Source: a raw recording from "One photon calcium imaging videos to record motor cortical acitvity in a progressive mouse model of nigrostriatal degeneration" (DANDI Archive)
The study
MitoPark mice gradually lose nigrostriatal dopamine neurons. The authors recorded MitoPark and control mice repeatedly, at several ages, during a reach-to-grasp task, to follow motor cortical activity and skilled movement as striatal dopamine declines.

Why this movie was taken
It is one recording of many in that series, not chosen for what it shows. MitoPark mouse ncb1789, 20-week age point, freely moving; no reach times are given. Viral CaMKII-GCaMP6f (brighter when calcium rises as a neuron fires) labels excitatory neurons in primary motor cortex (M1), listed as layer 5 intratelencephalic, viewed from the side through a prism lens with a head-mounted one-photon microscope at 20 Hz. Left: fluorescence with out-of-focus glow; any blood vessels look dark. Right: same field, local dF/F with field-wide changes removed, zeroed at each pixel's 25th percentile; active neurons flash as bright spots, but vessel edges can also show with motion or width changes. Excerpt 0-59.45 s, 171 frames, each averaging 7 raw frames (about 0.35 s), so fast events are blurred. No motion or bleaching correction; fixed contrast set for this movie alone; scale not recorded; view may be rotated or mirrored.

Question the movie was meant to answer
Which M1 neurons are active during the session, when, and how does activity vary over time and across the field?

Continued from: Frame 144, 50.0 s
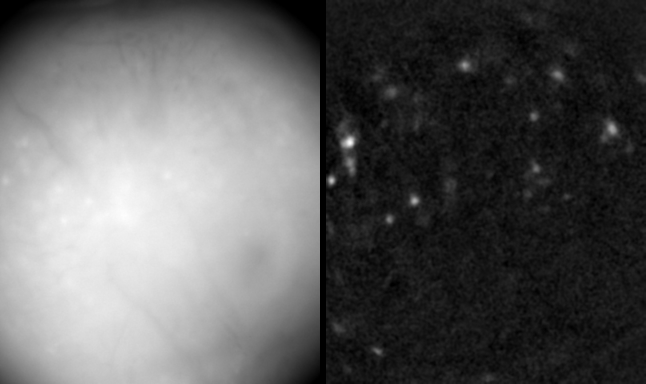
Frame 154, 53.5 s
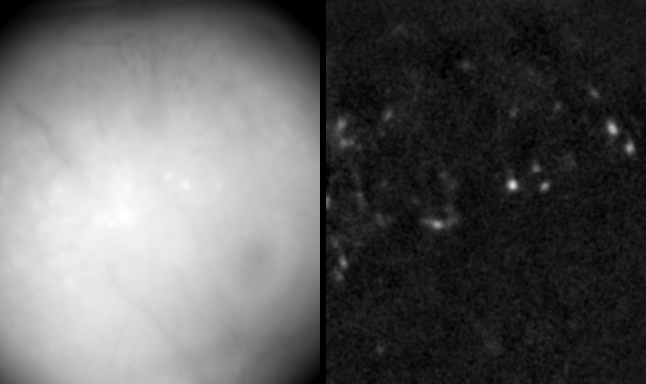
Strong firing hands over from the side cluster to a small mid-field group of M1 neurons. The upper cluster cell stays near saturation to 51.1 s, then fades with a time constant of about 1.7 s, as it did after earlier bursts, so its spiking may simply have stopped. Its signal is two fixed lobes, so a close neighbour may be firing with it. The edge-cut cell is faint by 51.8 s.

In the mid-field group, two touching cells brighten at 51.1 s, and a third becomes strong at 52.5 s and peaks at 52.8 s. A fourth, still weak at 52.8 s, becomes the brightest by 53.5 s as the third dims in place, so these are separate neurons taking turns; both show in raw fluorescence.

Nearby, two equally weak spots give way to a bright band peaking between them at 53.5 s. The third cell's stable position argues against displacement, so a third neuron or a process probably lit there.

A lower side cell peaks at 52.8 s with a short process toward the presumed pia. Across the field, one neuron stays active throughout, refiring at 51.1 and 52.8 s, and a neighbour joins strongly by 53.5 s.

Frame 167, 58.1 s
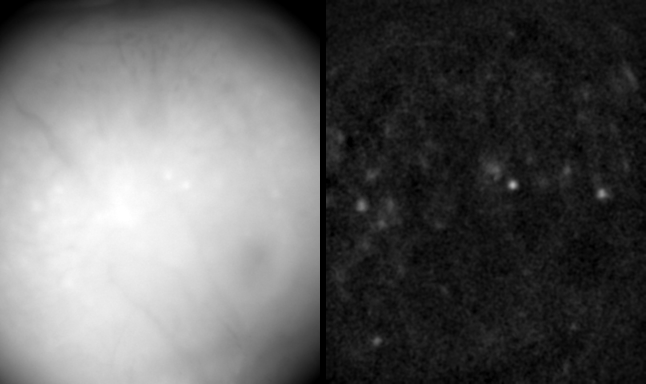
M1 firing thins out and then settles for about 1.5 s on one mid-field neuron, while side-cluster cells fire intermittently. The mid-field cell dims by 54.9 s, then saturates in place from 56.0 to 57.4 s while its neighbours stay dark. This is a second bout that calcium clearance cannot explain, so it probably received renewed input that its neighbours did not share. A faint line runs from its soma toward the presumed pia, perhaps its apical dendrite. By 58.1 s it eases as a diffuse, probably out-of-focus source appears beside it.

In the side cluster, two cells light at 54.9 s. The upper nearly vanishes by 56.0 s, whereas the lower dims and refires at 57.4 s as two neighbours strengthen, so their shared timing did not last.

The band I attributed to a third neuron or process returns as a crescent at 56.7-57.4 s. It borders the brightest glow in raw fluorescence, so tissue movement remains possible.

The distant pair fades, and another cell on that side is distinct only at 58.1 s.

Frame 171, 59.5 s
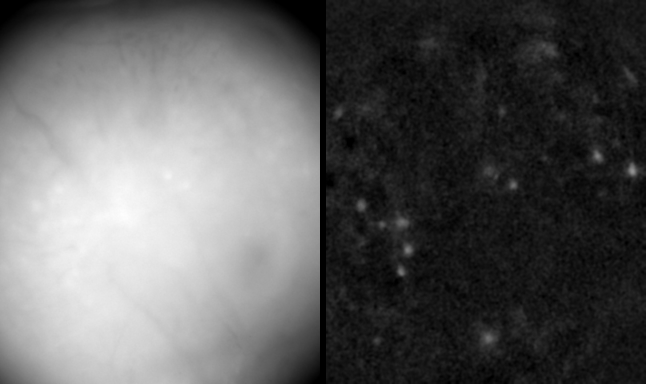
M1 firing spreads from one mid-field neuron to several separated groups as the excerpt ends. The mid-field cell dims steadily over 1.4 s but remains visible, at a rate that calcium clearance alone could give. The diffuse source beside it develops a brighter core by 58.8 s before fading too, so it is probably an out-of-focus neuron.

Three lower side-cluster cells strengthen by 59.1 s and stay active. On the distant side, the earlier leader fades as several cells appear from 58.4-58.8 s; by 59.5 s two dominate, one of which is faint until 59.1 s and rises sharply in the last frame. A diffuse source away from the presumed pia also builds up from 58.4 s, probably an out-of-focus neuron. A shared input could recruit these groups within about a second, but their rises are modest and spread out, and separate cells starting by chance would look the same.

Line-like texture at 59.1 s marks a small tissue movement, but these somata hold position. Broad patches toward the presumed pia outlast that texture, so dendritic tufts or out-of-focus cells are plausible. Without reach times or a control, this pattern cannot be attributed to dopamine loss.

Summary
M1 excitatory neurons fired sparsely and took turns for about a minute. Listed as layer 5 intratelencephalic cells, they are known from other work to excite one another and to project to cortex and striatum, where dopamine tunes their input's effect. Here, calcium reports their firing. Most falls share a time constant of about 1.4-2.1 s, so they mainly show clearance and blur when firing ends.

One side-cluster neuron led at 0 s. A dendrite-bearing neighbour and a mid-field cell held from about 3.5 to 5.9 s, and the neighbour fired again from 9.1 to 16 s. Four separated cells joined at 15.7-16.8 s, then diverged. Strong firing passed through a central neuron (21.3 s) to the side cluster (22-34 s), where all three early leaders or neighbours returned by 29.0 s, with another pair at 34.6-35.3 s. Three cluster neighbours strengthened within 0.7 s by 43.4 s but separated by 45.1 s; one of them, cut by the field edge, peaked at 46.5 s. Firing moved to mid-field cells at 51-54 s, narrowed mainly to one at 56.0-57.4 s, then spread to several groups by 59.5 s. Cells that start together seldom stay together.

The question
Partly answered. The movie shows which in-focus neurons were strongly active and when, to about 0.35 s. Activity was sparse, with about three or four cells clearly active in an average frame, intermittent and concentrated in a side cluster, with further cells mid-field, on the opposite side and toward the presumed pia. The region away from the pia was mostly quiet, apart from one cell that burst at 13.3 and 48.6 s. Frames at 0.0, 15.0, 29.0, 44.1 and 59.5 s show the changing active set. Raw fluorescence shows changes that saturation hides, but removing field-wide changes would hide a population-wide rise. Streaks and broad patches remain uncertain, although the tissue moved by less than a pixel. Spike counts, silent cells, reach timing and any effect of dopamine loss cannot be judged; a control recording at the same age also shows sparse, intermittent cells.

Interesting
1. Some neurons return as leaders. The soma that leads at 0.0 s is strongly active again near 28, 35-38 and 40-44 s; the one dominant at 15.0 s refires at 23.4, 28.3 and 30.8-32.5 s; the mid-field cell of 3-6 s refires at 26, 29 and 36 s. They may receive stronger input or be more excitable. Recurrence is clear; the cause is a guess, and high GCaMP expression could contribute. Test by tracking cells across sessions and ages, alongside controls and reach times.

2. Separated neurons sometimes start within about a second, then diverge (15.7-16.8, 34.6-35.3 s). Across the minute, however, onsets cluster no more than when each cell's onsets are shifted at random, so a shared input is not needed to explain this; a small group driven together could still escape that test. Compare full-rate onsets with reach times and tracked movement, then silence thalamic input.

3. Processes light with strong bursts and darken before their somata (9.1-9.8, 19.6-19.9, 40.9-41.6 s), and relight when the soma rises again (5.6, 10.8, 12.6, 14.3 s), probably through back-propagating spikes and faster dendritic clearance, as reported for layer 5 cells in visual cortex (PMC6974354). I am fairly confident they are dendrites, less so of mechanism. Two-photon soma-dendrite imaging with electrical recording would test this, including for local dendritic spikes.

